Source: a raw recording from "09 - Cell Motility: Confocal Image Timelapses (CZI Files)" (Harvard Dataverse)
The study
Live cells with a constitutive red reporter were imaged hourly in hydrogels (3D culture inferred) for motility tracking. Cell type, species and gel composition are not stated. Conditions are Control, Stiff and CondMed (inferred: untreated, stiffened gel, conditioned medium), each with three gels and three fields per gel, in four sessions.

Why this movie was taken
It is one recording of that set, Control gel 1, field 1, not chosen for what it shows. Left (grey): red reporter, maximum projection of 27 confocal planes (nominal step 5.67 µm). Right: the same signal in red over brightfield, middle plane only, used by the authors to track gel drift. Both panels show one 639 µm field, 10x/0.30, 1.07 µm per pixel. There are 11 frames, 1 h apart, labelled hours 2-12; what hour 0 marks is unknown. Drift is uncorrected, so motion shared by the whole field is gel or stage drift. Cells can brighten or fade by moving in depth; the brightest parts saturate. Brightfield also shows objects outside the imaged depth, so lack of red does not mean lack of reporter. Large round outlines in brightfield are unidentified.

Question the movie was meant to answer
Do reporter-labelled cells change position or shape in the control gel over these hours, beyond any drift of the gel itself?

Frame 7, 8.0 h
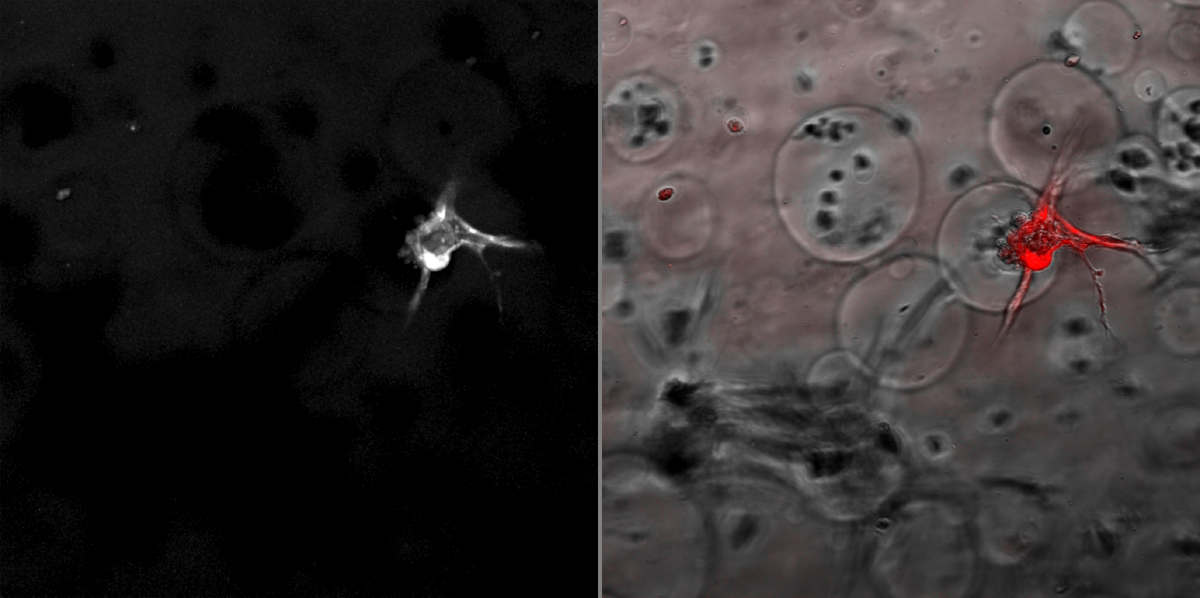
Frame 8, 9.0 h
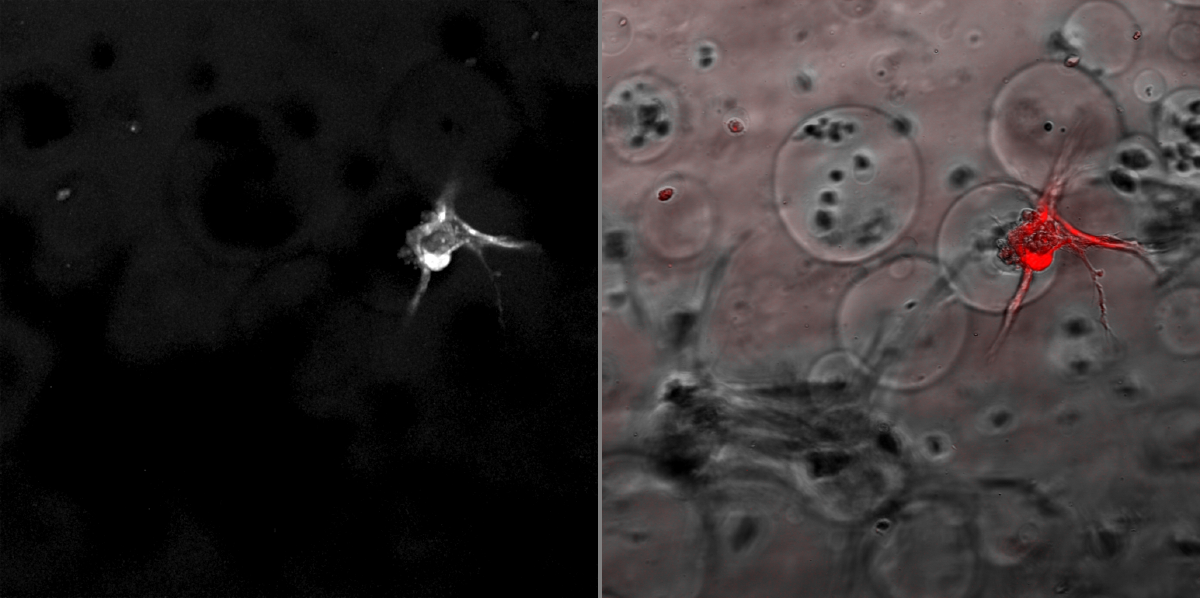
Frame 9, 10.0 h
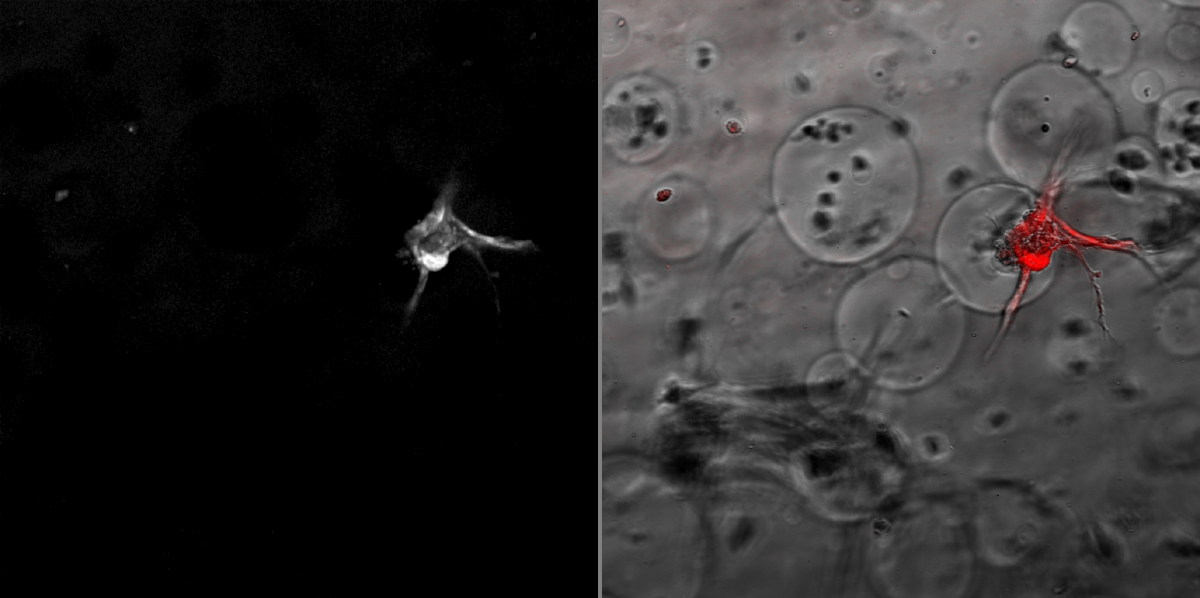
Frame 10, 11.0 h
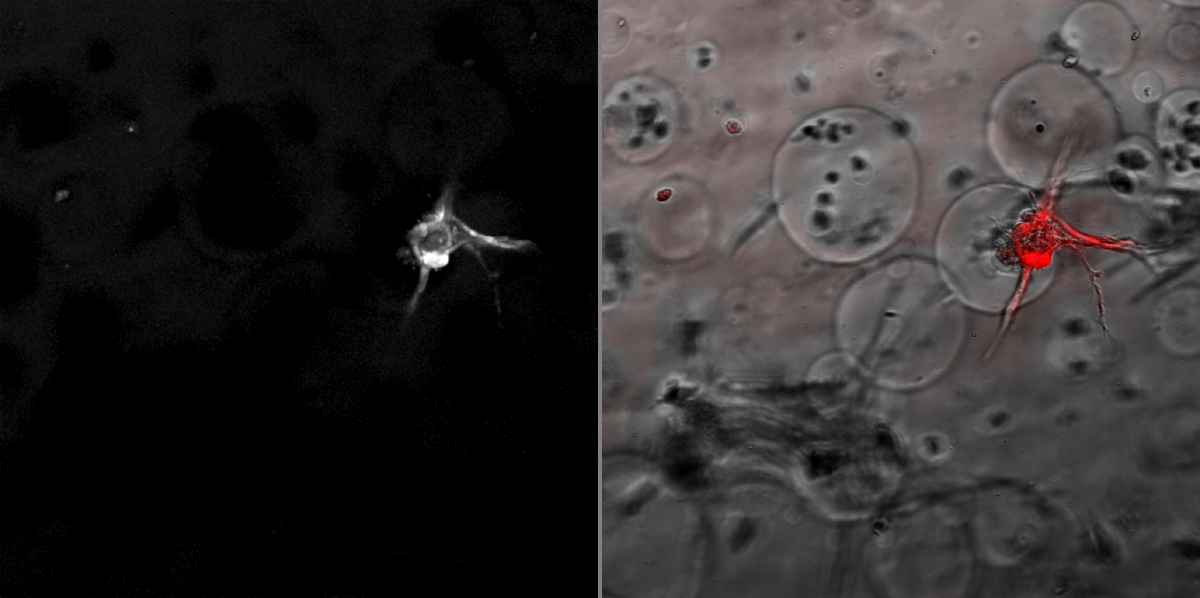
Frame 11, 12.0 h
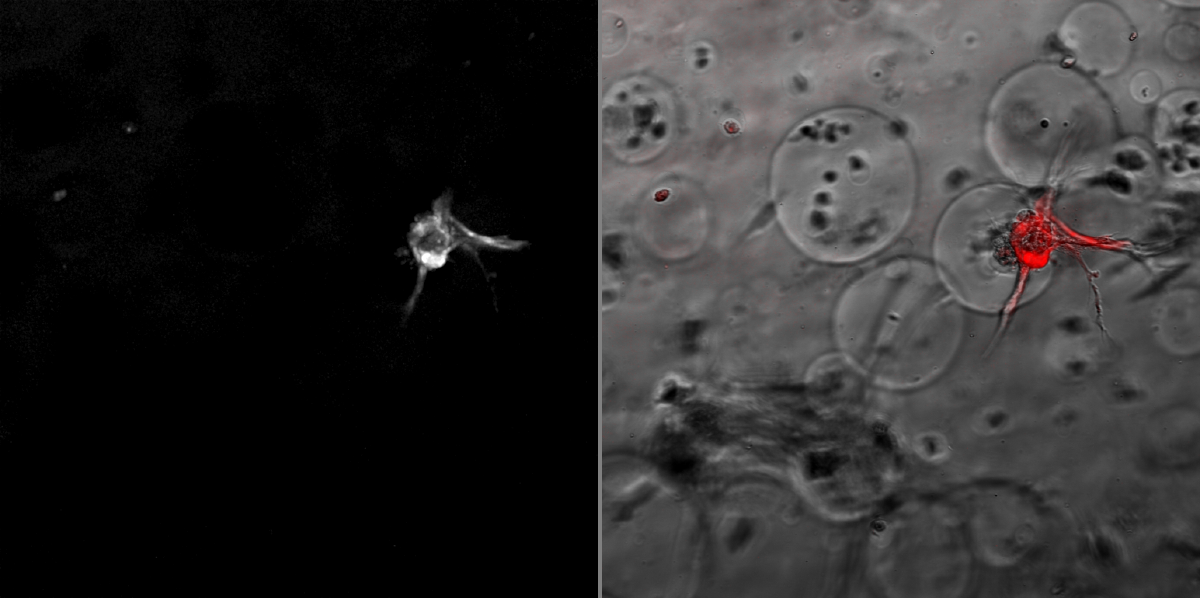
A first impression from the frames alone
Directed travel of an unlabelled spindle that stops and thickens at a round outline. Seen: the object keeps its long axis and advances about 25-40 µm per hour, its tip meets the outline by 10 h and it is shorter and thicker by 12 h, while nearby gel landmarks stay put. Inference: this fits a crawling cell whose front is stalled or captured at the interface while the rear closes up. The study tracks motility through the reporter, so a mover without detectable reporter would be missed, and a count based on reporter alone could understate motility in this gel. Absence of red does not prove absence of reporter, because the object may lie outside the imaged depth.

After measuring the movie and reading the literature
Crawling cell reaches round outline, shortens from behind
In brightfield, one thin cell-like body with no visible red signal leaves a dark clump, meets a large round outline with a fine process and then draws its body and tail after it; its blurred edges suggest the red is missing because it lies outside the imaged depth.

Tests that could not be run come first: no nuclear or membrane label, no raw z-stack and no longer movie were available, so cell identity, true contact in depth and arrest are untested.

What is seen, in 1 object of 1 movie: a thin dark body emerges beside the dark clump at about 7 h and moves up and right along a curved path, at about 32-36 um/h (or 20 um/h for the 10-11 h step, depending on segmentation), while registered landmarks stay put. A faint process reaches the large round outline by 9 h, z -6 against the rest of the outline and beyond -13 from 10 h, but only about -2 at 7-8 h. In the last hour the tail comes forward and length falls from 83 to 64 um at the lowest of three thresholds, with the same direction at the others.

The first reader's account needs correcting. The long axis turns by about 30 degrees; thickening is small and threshold dependent while silhouette area falls; and the body slows to 17 um/h but has not stopped. Focus also shifts slightly in that hour, edge width 5.0 to 4.5 px, so part of the shortening could be optical.

The order of events is the usual crawl of an elongated cell, described for dermal fibroblasts in PEG gels (PMC3857815, opened). What is left as new is only the round outline as the place of contact, and travel ending on an outline was seen in 0 of 5 other movies. Capture by the outline is not shown.

Is it unlabelled? It shows no red above surroundings in 6 of 6 frames. The red panel is a maximum projection of a limited stack and brightfield is one plane with a greater visible depth, so this mismatch can produce an 'unlabelled' cell. In CondMed Gel1 Image3, 6 of 7 red objects lose their red while 2 others gain it, and one becomes the same dark silhouette in the haze. Its edges blur from 3.4 to 4.2-4.7 px as it does so. The spindle's edges are 4.2-5.0 px, against 2.6-3.0 px for two red processes in the same movie. This favours a cell outside the stack, about 75%, over a reporter-negative one, about 20%; these are judgements. Against it: only 2 of 21 red objects fade outside CondMed, one calibration cell was used, blur depends on shape, and I revised the blur measure after a first version gave a sharp 2.0 px at 8 h, where a dark block adjoins.

The caution that remains is practical: red-only tracking can miss cells by depth, which the record itself warns about.

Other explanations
1. Truly reporter-negative or silenced motile cell (about 20%): not excluded. For: no red in 6 of 6 frames; fading by depth is rare in the control movies (1 of 16 red objects), though a cell can also lie outside the stack throughout. Against: its blur matches a reporter-positive cell that left the stack.
2. Fixed fibre or process tilting through focus (under 7%): against, the tail leaves its old place, the body moves about 115 um, orientation changes, landmarks are fixed.
3. Gel or stage drift (under 2%): registration excludes it.
4. Two objects linked across 1 h gaps (about 10%): 7-9 h positions lie partly beside the dark block; later overlap is good.
5. Focus or tilt contributing to the 11-12 h shortening (about 30%): edge width changes 5.0->4.5 px; one plane cannot separate it.
6. Capture or arrest caused by the outline: untested, 1 cell, about 3 h, still moving. Overlap in projection of the light path with an outline at another depth is not excluded, and the blurred edges make that more of a concern.

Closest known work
Nearest: PMC3857815 (opened, passages): human dermal fibroblasts in MMP-degradable PEG gels move by elongation, attachment, cell body contraction/translocation and rear-end release (text and Fig. 3A caption). Same: order of events in an elongated cell in a 3D gel. Differs: known cell type, 10 min frames, no round outline; speed values not obtained. Left as new: only that the process meets a round outline, in one cell.
PMC7984637 (opened, passages): rear retraction modelled in 3D matrix, mesenchymal cycle described. Differs: mechanism and modelling, no gel interface.
PMC9872392 (opened, passages): transmitted-light tracking of unlabelled cells in 3D chambers; says fluorescence may be lost by bleaching and z position distorts shapes. Differs: a tracking method, not depth loss from a hydrogel stack.
PMC6863396 (search abstract only): membrane tension and rear retraction.

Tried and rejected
Drift: rejected by registration. Dent in the outline at contact: radius profiles overlap apart from noisy peak picks, no deformation claimed. Frame 4-5 segmentation with a late reference gave false fragments, rows discarded. Path centroids at frames 7-8 contaminated by the dark block, not used. Left-mover frame 11 centroid jumped to residue, discarded. First edge-width version: the CondMed cell rose 1.8->4.0 px and main spindle frame 7 gave 2.0 px, a sharp value that goes against the depth reading; the rest was cut from the output. The wide profile can include the adjacent dark block, so I redid it with local profiles and two in-stack controls (frame 7 gives 4.2 px). The method was thus changed after seeing one value. Daughters of one division: no rounded mitotic cell seen, not claimed. Haze against brightfield: correlations -0.13 to 0.52, haze source left open.

